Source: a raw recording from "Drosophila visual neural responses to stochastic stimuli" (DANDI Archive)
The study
The authors image neurons of the motion-detection circuit in the optic lobe of living fruit flies viewing visual stimuli. They alter ion channel expression in single cell types to ask how the timing of inputs to the direction-selective T4 and T5 cells sets the speed tuning of motion detection.

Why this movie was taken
It is one of many recordings, made to measure the activity of individual cell types in manipulated and control flies. This female carries RNAi against the potassium channel slowpoke in Mi1, a medulla neuron that excites T4. Mi1 neurons express GCaMP6f (brighter when calcium rises). One two-photon fluorescence panel (930 nm excitation), grey scale; scale not recorded. The excerpt is raw frames 8689-9468 of 11577, 4 averaged per frame: 195 frames, 0-59.69 s, about 0.31 s apart, assuming 13 Hz (the series header says 3 Hz, taken to be an error). The session used visual stimuli, but what was shown, and when, is not stored. Frames appear already motion-corrected (black margins or jumps possible); smoothed by 1 px, fixed contrast, gamma 0.9, enlarged 2x, possibly rotated or mirrored. Stripes or uniform flicker are probably stray stimulus light. The clip was not chosen for its content and may be uneventful.

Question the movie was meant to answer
Does fluorescence in the labelled Mi1 neurons change over the minute, and if so where, when and with what time course?

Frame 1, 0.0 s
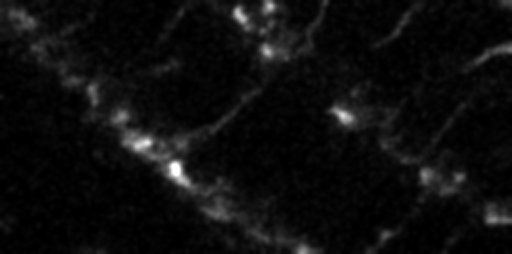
The labelled cells are Mi1 neurons, columnar cells that normally occur once per medulla column and carry brightness signals from outer to inner medulla. In other work, Mi1 receives lamina input, chiefly from L1, in outer layers M1 and M5, depolarizes to light increments, and releases acetylcholine onto T4 dendrites in M10 (PMC5435463 for the L1-Mi1-T4 route and transmitter). Its response timing helps determine T4's speed tuning. Here RNAi targets slowpoke, a calcium-activated, voltage-gated potassium channel that would help repolarize the membrane. Its loss could alter the size or duration of Mi1 responses, although this fly alone, without a control, cannot show that.

The Mi1 arbors form two roughly parallel rows: a nearly continuous band of varicosities and a more broken row of clusters, joined by at least one thin neurite, with other neurites running on beyond the second row. I read the band as probably the M9/10 terminals and the clusters as M5 arbors, but orientation is not recorded. GCaMP6f is brightest in a few compact swellings, one saturated at its core, and dim in the neurites. A single frame cannot separate raised calcium from more indicator or a thicker neurite in focus, so this serves as the reference state, with stimulus unknown.

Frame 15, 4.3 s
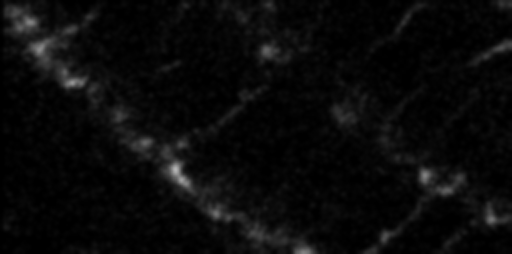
Calcium in the Mi1 arbors probably falls together across several columns and in both layers, after about 3 s at a high level. In the middle of the presumed M9/10 band, the two brightest swellings strengthen until about 2.8 s. Between 3.4 and 4.3 s they dim, along with the arbors just down the band, the neurite running to the presumed M5 row and the M5 clusters nearest to it. The mid-band parts pass halfway within about 0.3 s of each other, near 3.7-4.0 s. A fall over about 1 s is slow enough for GCaMP6f to follow. Such shared timing suggests that a common excitatory drive, perhaps visual, ended and calcium was cleared.

The change is not uniform. The lower-right M5 cluster loses only about a fifth of its signal, and terminals at the upper-left end of the band roughly double. Columns seeing different parts of a stimulus could differ this way. Some thin neurites also change clarity, so the tissue probably shifted or tilted in depth as well. One fall cannot show whether a stimulus caused it, and it says nothing about slowpoke loss.

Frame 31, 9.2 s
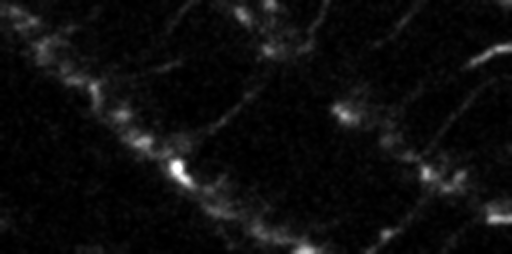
The mid-band Mi1 arbors stay low for 4-5 s and then regain calcium together, so a common drive probably switches back on. The terminal just up the band from the brightest swelling sits at about a quarter of its earlier level from 4.9 to 8.3 s. From 8.3-8.6 s the brightest swelling climbs back into saturation. Terminals up and down the band, the neurite toward the presumed M5 row and the cluster near its far end begin to rise over the same second. A rise shared along these arbors fits depolarization opening calcium channels in several Mi1s at once, as a visual stimulus could produce. It reverses the equally shared fall near 4 s.

Other Mi1 arbors keep different timing. The far upper-left terminals peak at 5.5-6.2 s, while the mid-band is low, and dim by 6.8 s. The middle M5 cluster, faint at 4.3 s, strengthens before the others and is up by 7.4 s. Columns viewing different parts of a stimulus could differ this way. Outer neurites and a fine process beside the band also sharpen and fade, so tissue moving through focus adds to the differences. The recovery does show that the earlier loss was reversible, not bleaching.

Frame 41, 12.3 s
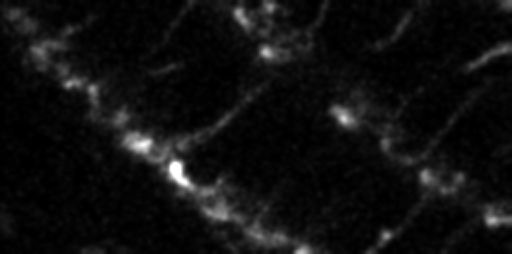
The Mi1 arbors now hold high calcium for about 3 s across the middle and lower band, the connecting neurite and the M5 cluster at its far end. The brightest swelling stays saturated, so any further rise in it is hidden. Its neighbour up the band, the arbors just down the band and the connecting neurite go on climbing, each well above its 9.2 s level by 12.3 s. GCaMP6f would dim within about a second of calcium being cleared, so the plateau needs continuing calcium entry, probably from sustained or repeated depolarization. In other work, Mi1 terminals answer a 5 s full-field light step with a transient and then a sustained plateau (PMC13211874). A sustained visual drive would therefore fit, although the stimulus here is not recorded.

Focus changes during the plateau without ending it. Around 10.8-11.7 s the upper-left terminals and some outer neurites fade while the lower-right neurite becomes more continuous, and by 12.3 s much of this has reversed. Because the terminals stay bright through that shift, focus alone cannot set their level. The persistence cannot be credited to slowpoke loss.

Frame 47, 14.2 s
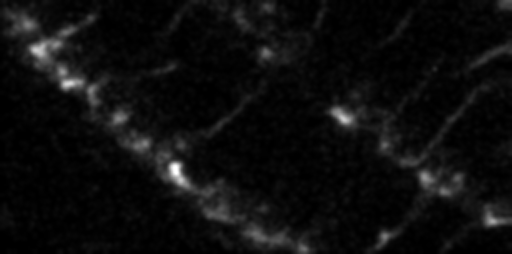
Calcium falls for a second time across the mid-band Mi1 arbors, about 10 s after the first fall near 3.8 s, which points to a regularly repeated drive. The terminal just up the band from the brightest swelling fades after about 12.9 s and passes halfway near 13.9 s. The brightest swelling, the arbors just down the band, the connecting neurite and the M5 cluster near its far end decline in the same second. A shared decline this fast fits cells repolarizing and clearing calcium. The brightest swelling still has a small saturated core, so part of its fall is hidden. The low and high periods so far have each lasted roughly 5 s, as alternating visual stimulus periods might.

The upper-left terminals strengthen stepwise to 14.2 s as the mid-band falls, as they did at 4.3 s. Columns viewing different parts of a stimulus could oppose each other. However, a side branch there and a neurite beyond the right-hand M5 clusters also sharpen, which favours a recurring shift in depth at that end. The middle and lower-right M5 clusters keep their signal so far.

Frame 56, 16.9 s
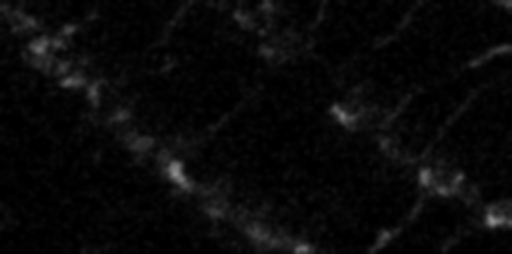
Calcium completes its second fall across most Mi1 columns in view and reaches the low state. The brightest mid-band swelling drops out of saturation by 14.8 s and reaches less than half its plateau signal by 16.9 s. The terminal just up the band and the connecting neurite are already near their lowest levels by 15.4-16.6 s. The middle M5 cluster dims after 16.0 s, and the lower-right M5 cluster loses about 40% between 15.1 and 16.9 s, later than the mid-band. Reduced excitatory drive would fit, and in other work Mi1 calcium returns to baseline when light goes off (PMC13211874), but no stimulus timing is available to test that here.

The later fall of the lower-right arbors could reflect columns with a different view, or a brief improvement in focus, since the neurite near them sharpens at 14.8 s before fading. The upper-left terminals hold to about 15.1 s, when the endmost one briefly brightens, and then fade unevenly. A narrow motion-correction margin at 14.5-15.1 s shows that the brain was also shifting sideways, so some depth change is likely on top of the calcium fall.

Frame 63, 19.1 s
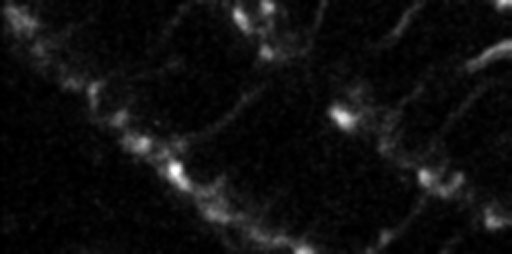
Calcium rises again in several Mi1 columns and in both layers, about 10 s after the previous onset, so the drive appears to repeat on a regular schedule. The upper varicosities of the M5 cluster beyond the connecting neurite step up first, between 18.2 and 18.5 s, and the middle M5 cluster also strengthens. By 19.1 s the brightest mid-band swelling is saturated at its core again, the terminal just up the band has about tripled from its low, and the lower-right M5 cluster has brightened as well. The connecting neurite recovers more slowly and is only partly back. A rise within about 1 s fits depolarization and calcium entry in many Mi1s at once.

The low state before this lasted about 5 s, like the earlier one. Some outer neurites strengthen too, and a thin motion-correction margin appears at 18.5 s, while the upper-left terminals stay low. Movement therefore still affects the view. It is a poor explanation for arbors rising together in both rows and at both ends of the M5 row.

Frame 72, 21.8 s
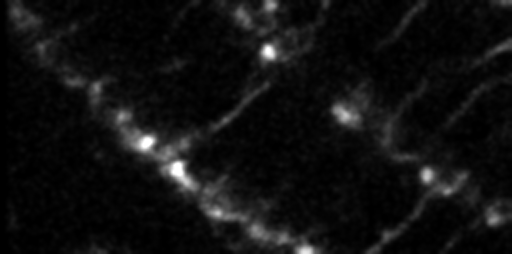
The Mi1 arbors sustain their third high period, and calcium goes on building along the mid-band column. The terminal just up the band from the brightest swelling nearly doubles from 19.1 s, with fluctuations, and saturates at its core by 21.5-21.8 s. The connecting neurite and the lower swelling of the M5 cluster at its far end climb over the same 2-3 s. The brightest swelling stays saturated. GCaMP6f rises within a few tenths of a second, so a ramp this slow would reflect sustained or growing drive rather than indicator lag, with drift into focus a possible contributor.

Within that M5 cluster, the upper varicosities behave differently: they peak at about 19.4 s and then decline, as the middle M5 cluster does more weakly. These arbors could carry a more transient response than the mid-band terminals, or belong to other columns or depths. My earlier notes treated the cluster as one unit, but probably only its lower swelling follows the mid-band closely.

Focus still changes: the lower-right neurite becomes more continuous, the thick outer neurite weakens, and a motion-correction margin appears at 21.8 s.

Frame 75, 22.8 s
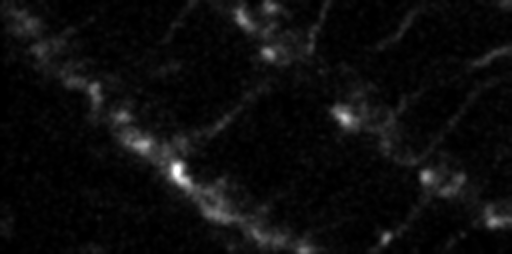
Mi1 calcium is still in its third high period, and the dip at the end of this second is probably mostly movement. To 22.5 s the brightest swelling, the terminal just up the band, the connecting neurite and the lower swelling of its M5 cluster all remain high. At 22.8 s they weaken together in a single step. The upper varicosities of that cluster, briefly brighter at 22.2 s, and the middle and lower-right M5 clusters weaken as well.

The outer neurites, which have shown no clear part in the earlier rises and falls, dim in the same frame, and the lower-right neurite fades except for one bead. A loss shared by responding arbors and these neurites is what a brief shift in depth would produce. Synchronized repolarization remains possible, but one frame cannot establish it. The brightest swelling keeps a saturated core, so any fall in it is partly hidden. The high period has so far lasted about 3.5-4 s, shorter than the previous one.

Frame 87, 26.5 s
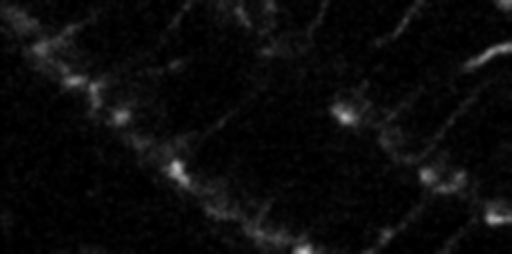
Calcium falls for a third time across the mid-band Mi1 arbors, again about 10 s after the previous fall. The dip at 22.8 s is gone by 23.1 s, when the brightest swelling, its neighbour up the band and the middle M5 cluster are high again. Between 23.4 and 24.0 s these parts drop together, with the arbors just down the band and the M5 cluster beyond the connecting neurite. The mid-band passes halfway near 23.4-23.8 s, matching the falls near 3.8 and 14 s. A fast drop with a slower tail to about 25.8 s fits drive ending and calcium being cleared. The repetition makes a periodic visual stimulus the likeliest cause. The brightest swelling falls with its neighbour, so nothing requires it to belong to a separately driven Mi1.

The lower-right M5 cluster holds until about 24.9 s and then dims, late as before. The middle M5 cluster partly recovers at 25.2 s. By 26.5 s some upper-left terminals and the thick outer neurite sharpen while the mid-band stays low, so depth shifts continue alongside the cycle. Slowpoke loss cannot be inferred from the decay.

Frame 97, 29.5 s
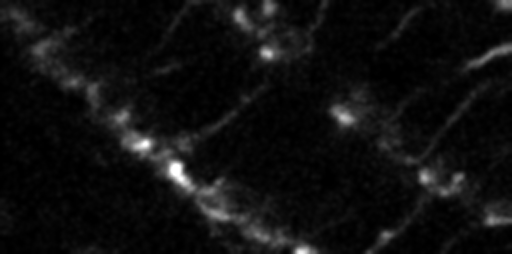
Calcium rises for a third time in the mid-band Mi1 arbors, again about 10 s after the previous onset, ending a low of about 5 s. From the minimum at 28.0 s, the two brightest terminals, the connecting neurite and the lower swelling of its M5 cluster step up together by 28.6 s. The terminals climb into saturation by 29.5 s. The arbors down the band follow over the next few tenths of a second, and the middle and lower-right M5 clusters brighten as well, the latter by about 40%. A rise shared by both layers and many columns fits depolarization by a common, probably visual, drive. The two brightest terminals rise together, as expected of one cell or of neighbours with the same input.

The upper varicosities of the M5 cluster join mainly by 28.9-29.2 s. The upper-left terminals and their side branch, clearer at 27.7-28.0 s, instead fade. The thick outer neurite, already bright before the onset, dips at 28.0 s and returns by 28.6 s. A depth shift therefore coincides with the onset, but it does not explain the recurring timing.

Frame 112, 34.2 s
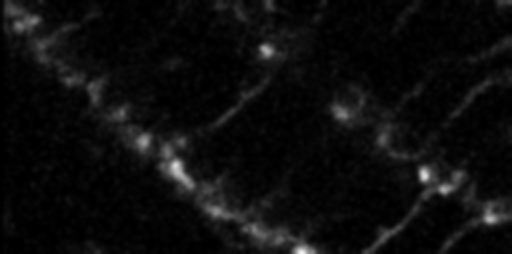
The Mi1 arbors hold high calcium for about 4 s and then lose it together, in the fourth fall at the same 10 s spacing. From 29.5 to 33.5 s the brightest swelling stays saturated, its neighbour up the band fluctuates at a high level, and the arbors down the band and the M5 clusters are high too. The plateau implies continuing calcium entry. Between 33.5 and 34.2 s both terminals, the down-band arbors and the middle M5 cluster drop sharply. Drive ending and calcium being cleared would fit a fall this fast, and its regular timing makes movement an unlikely main cause.

The column does not fall quite as a unit. Most of the connecting neurite stays visible, losing its end near the band, and the lower swelling of its M5 cluster dims modestly while the upper varicosities fade strongly. The lower-right M5 cluster still holds, and the neurite leading to it sharpens as the thick outer neurite fades. A depth shift therefore accompanies the fall and could make some parts seem to lag. Calcium clearing faster in terminals than in neurites is another possibility.

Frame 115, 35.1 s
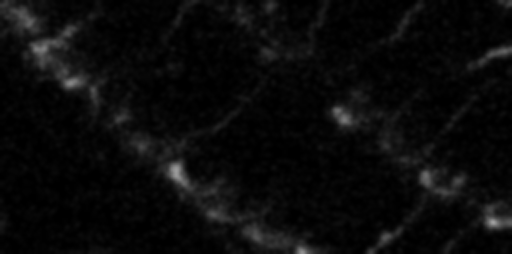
The fall spreads through the rest of the mid-band Mi1 arbors, completing the return to low calcium. The brightest swelling weakens further by 35.1 s, and its neighbour up the band fades to a faint patch. The connecting neurite and the lower swelling of its M5 cluster, only modestly dimmed at 34.2 s, now drop to about 40% of their values then. The lower-right M5 cluster loses a similar share, again trailing the mid-band. The whole decline takes about 1.5 s, within the range expected when excitation stops and GCaMP6f follows calcium clearance. The lag of neurite and M5 arbors shows that the fall was staggered rather than confined to the terminals.

Focus contributes to the detail. The neurite's end near the band becomes traceable again even as the whole neurite dims, the lower-right neurite fades, and the thick outer neurite returns. The upper-left terminals and their side branch strengthen from 34.8 s, again opposing the mid-band. The middle M5 cluster, already down at 34.2 s, and the outermost right-hand one largely hold, so the columns differ in how strongly they join the cycle.

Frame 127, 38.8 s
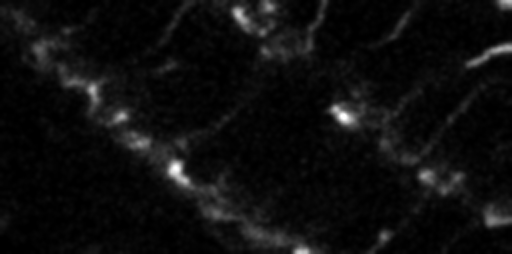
After another low of about 4 s, calcium begins its fourth rise in several Mi1 columns, about 10 s after the previous onset. From 35.1 to 38.2 s the mid-band terminals, connecting neurite and lower M5 swelling stay near their minimum. Between 38.2 and 38.8 s the brightest swelling, the terminals just up the band and the middle M5 cluster strengthen, and the upper varicosities of the M5 cluster beyond the connecting neurite more than triple. A rise within 0.6 s is fast enough for depolarization to drive through calcium entry, and the timing again fits a repeated stimulus.

The arbors do not rise equally at first. The upper M5 varicosities lead, while the connecting neurite and the lower-right M5 cluster gain little, as at the onset near 18.5 s. A repeated lead suggests that these M5 arbors respond earlier or belong to columns driven slightly earlier. Outer neurites also sharpen and the lower-right neurite fades to a bead, so tilt could add to the difference. The middle M5 cluster brightened briefly at 35.7 s without a matching rise in the mid-band, so its drive or depth also varies independently.

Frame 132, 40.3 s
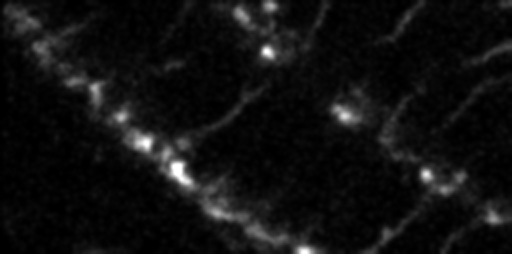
The fourth rise spreads along the mid-band Mi1 column and its neighbours until calcium is high throughout. The connecting neurite strengthens from 39.4 s, and the lower swelling of its M5 cluster emerges then and brightens sharply by 40.3 s. The terminal just up the band rises by 39.7 s, dips, then reaches saturation at 40.3 s. The brightest swelling is saturated throughout, hiding any further rise. The arbors just down the band and the lower-right M5 cluster climb over the same second. Depolarization and calcium entry along several Mi1s would fit, with a common input setting the timing.

The earliest arbors have a different course. The upper varicosities dip at 39.4 s and recover by 39.7 s, and the middle M5 cluster falls a little from its first peak but stays well above its low. These M5 arbors therefore lead the mid-band again.

The thick outer neurite fades and the lower-right neurite becomes continuous, much as at 21.8 s. Focus may recur at the same stage of the cycle and exaggerate some gains, but other thin outer neurites do not show the terminals' large rise.

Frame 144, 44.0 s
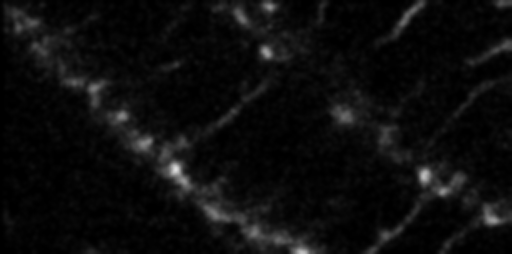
The Mi1 arbors hold their high calcium for about 3 s and then enter the fifth shared fall, again about 10 s after the last. Between 43.4 and 44.0 s the two brightest mid-band terminals, the terminals farther up the band, the arbors just down the band and the lower swelling of the M5 cluster beyond the connecting neurite dim together. Both that neurite and the lower-right one stay traceable, so a simple loss of focus is not enough. Drive ending and calcium being cleared would fit a fall this fast.

During the plateau, the terminal just up the band and the lower M5 swelling dip after 40.3 s and peak together at 43.4 s, which fits one cell but would also follow from shared input. The brightest swelling stays saturated, most widely at 42.2 s.

Depth still changes: at 43.4 s the lower-right neurite becomes continuous and its cluster brightens, while at 44.0 s one thin outer neurite sharpens and the upper-left side branch fades. The middle M5 cluster also loses signal by 44.0 s, having begun to weaken by 43.4 s.

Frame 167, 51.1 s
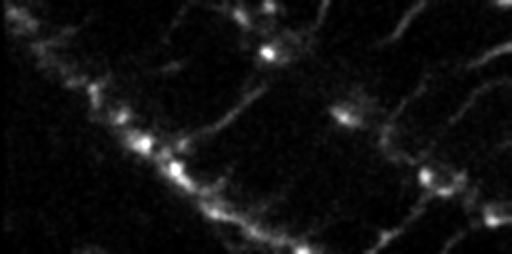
Calcium reaches its fifth low and then rises a fifth time across the mid-band and M5 arbors, keeping the 10 s rhythm. The connecting neurite, the lower swelling of its M5 cluster and the terminal just up the band fade by 45.2-45.8 s, while the brightest swelling declines more slowly to its minimum at 48.0 s. The terminals begin to recover at 48.6 s and pass halfway near 49.5 s, after a low of about 5 s. The arbors down the band and the middle, lower-right and outermost M5 clusters brighten with them. The neurite and lower M5 swelling follow, the latter saturating at 51.1 s. Shared drive and calcium entry fit best, because onsets and falls have recurred with nearly constant spacing. Irregular drift would not produce that.

The upper-left terminals show no matching rise, apart from a brief brightening of the endmost one at 49.5 s, so those columns may lie outside the stimulus or respond weakly. The thick outer neurite, bright at 48-49 s, dims by 50.2 s as terminals brighten, so uniform refocusing cannot explain the rise, though some tilt accompanies it.

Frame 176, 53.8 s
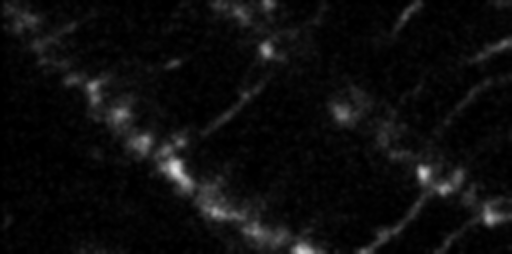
The Mi1 arbors keep high calcium until about 53.2 s and then begin their sixth shared fall, on the same 10 s schedule. The terminal just up the band and the lower swelling of the M5 cluster beyond the connecting neurite dip at 51.7-52.0 s and recover by 52.9 s, a fluctuation within the plateau rather than its end. From 53.5 to 53.8 s they drop again, together with the brightest swelling, the arbors just down the band and the middle M5 cluster. The brightest swelling is saturated to 53.5 s, so the start of its fall may be hidden. Drive ending and calcium being cleared would fit.

The middle M5 cluster follows much the same dip, recovery and fall. Shared timing is therefore weak evidence that arbors belong to one cell, because common input alone can link separate Mi1s.

The lower-right M5 cluster largely holds so far, as it did at the start of several earlier falls. Its neurite sharpens at 53.8 s while the connecting neurite loses its end near the band, much as at 34.2 s. A small tilt may therefore recur at this stage of the cycle. Slowpoke loss cannot be inferred from the decay.

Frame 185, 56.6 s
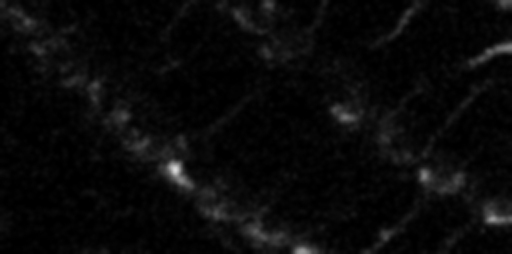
Calcium completes its sixth fall and settles into the low state across the mid-band Mi1 arbors. The terminals just up the band, the connecting neurite and the lower swelling of its M5 cluster reach or approach their minimum by 54.5-55.4 s and stay there. The arbors just down the band fall to less than half of their plateau level. The shared decline over about 1.5 s fits drive ending and calcium being cleared. The brightest swelling also loses about 40% or more of its signal, but it remains the brightest structure in view, probably because it is rich in indicator or has a higher resting calcium, and it fluctuates without a real recovery.

The lower-right M5 cluster dims later than the mid-band, as in earlier cycles. At 55.4 s the middle M5 cluster and the thick outer neurite step up briefly, and thin processes beyond the M5 row become traceable, while the outermost M5 cluster holds. These opposed changes favour some tilt during the low state. They are smaller than the common fall and do not recur with its regularity.

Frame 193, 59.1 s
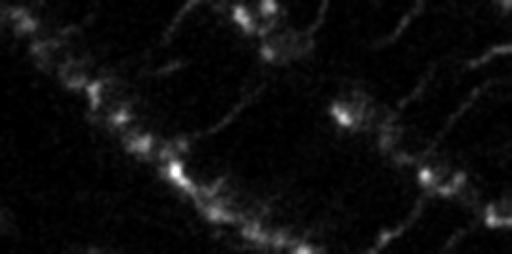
Calcium ends its sixth low and rises a sixth time across several Mi1 columns, about 10 s after the last onset. The brightest mid-band swelling reaches its minimum at 57.8 s, when the middle M5 cluster is also dim. From 58.2 s the upper varicosities of the M5 cluster beyond the connecting neurite lead again and are high by 58.8 s. The swelling saturates at its core by 58.8 s, and terminals up the band, the arbors just down the band, the middle M5 cluster and the lower-right M5 cluster have all strengthened by 59.1 s. A rise over about 1 s fits renewed depolarization and calcium entry, and its predictable timing fits a repeated visual stimulus.

The terminal just up the band and the connecting neurite are only beginning to recover, as at earlier onsets. Some thin outer processes also change, and the thick outer neurite dims and only partly recovers, so a small depth shift probably accompanies the rise. The return to saturation argues against progressive bleaching. Without stimulus records or a control fly, the visual cause stays an inference and no effect of slowpoke loss can be identified.

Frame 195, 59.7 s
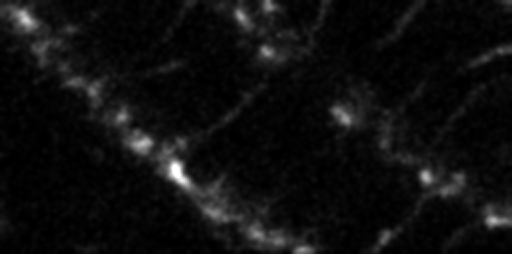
Calcium continues its sixth rise in the mid-band Mi1 arbors, interrupted by a one-frame dip that movement could explain. The brightest swelling and the terminal just up the band dim at 59.4 s. By 59.7 s both are higher than before, while the connecting neurite, the lower swelling of its M5 cluster and the arbors just down the band also gain. The upper varicosities of that cluster, which led the rise, have already passed their peak. The endmost upper-left terminal brightens by 59.4 s and holds, whereas the middle M5 cluster dims and only partly recovers, so depth or column differences persist.

Over the minute, Mi1 calcium probably alternates between a high and a low state with a period of about 10 s. Falls come near 4, 14, 24, 34, 44 and 54 s and rises near 9, 19, 29, 39, 49 and 59 s. The cycle is strongest in the mid-band, weaker in the right-hand M5 clusters and absent from the upper-left terminals, and its high level does not decline. A repeated visual stimulus of about 5 s alternating with about 5 s of another condition is the simplest explanation. Depth shifts add irregular changes on top.

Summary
Mi1 neurons carry brightness signals from outer to inner medulla and, in other work, excite T4, with timing that helps set its speed tuning. Here RNAi targets slowpoke, a potassium channel that would help repolarize them. GCaMP6f marks two rows of arbors, probably M9/10 terminals and M5 clusters, joined by a thin neurite.

Mi1 fluorescence alternated between a high and a low state with a period of about 10 s, through six falls (near 4, 14, 24, 34, 44 and 54 s) and six rises (near 9, 19, 29, 39, 49 and 59 s). Each state lasted about 5 s, and each change took roughly 1-2 s. About 80% or more of the variation in the mid-band terminals, the connecting neurite and the lower M5 swelling follows this cycle. The terminal next to the brightest swelling changed about fourfold and the neurite nearly threefold. The right-hand M5 clusters changed by roughly 1.2-1.4 times, and the upper-left terminals did not follow. The high level was the same in all cycles, so bleaching was negligible. Irregular depth shifts were superimposed.

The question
Yes. Fluorescence changes strongly and periodically, mainly in the mid-band and the M5 clusters. The frames at 0.0, 16.9, 29.5 and 59.7 s show examples of both states. Most of the cycle is probably calcium: it is nearly synchronous in both layers, sideways shifts hardly follow it, and thin outer neurites change by less than 20%. A repeated visual stimulus is the likeliest cause. In another study, control Mi1 terminals answered 5 s of light with a transient and a sustained plateau and returned to baseline in the following 5 s of dark (PMC13211874). The stimulus here is not stored, so light steps, flicker or motion blocks cannot be told apart. Some depth change locked to the cycle also remains possible. The times depend on the assumed 13 Hz, which the round 10 s period supports. A period near 10 s is also the strongest in two other slowpoke-RNAi flies and three control flies, weakly in two of those controls, so the cycle itself is not a slowpoke effect. Saturation flattens the highest peaks.

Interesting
1. The upper M5 varicosities, and less clearly the middle M5 cluster, lead the mid-band terminals by roughly 0.5-1 s (clear at 18.5, 38.8 and 58.8 s) and then decline. They may be more transient or view a different part of the stimulus. I am fairly confident of the lead, not of its cause. Receptive-field mapping with a calcium-insensitive red marker would test this.

2. The upper-left terminals ignore the cycle and sometimes brighten when the mid-band falls (4.3 and 14.2 s), but not consistently. Their columns may lie outside the stimulus, or depth shifts may dominate there. The lower-right M5 cluster follows the cycle but often falls up to about 1.5 s late, as its neurite sharpens, so focus may contribute. Confidence is low. Volumetric imaging would separate the two.

3. The plateau lasts as long as the high state. Since control Mi1 can also sustain its response, it need not reflect slowpoke loss. Aligning rise and decay times to logged stimuli in RNAi and control flies would show whether the channel changes response timing.

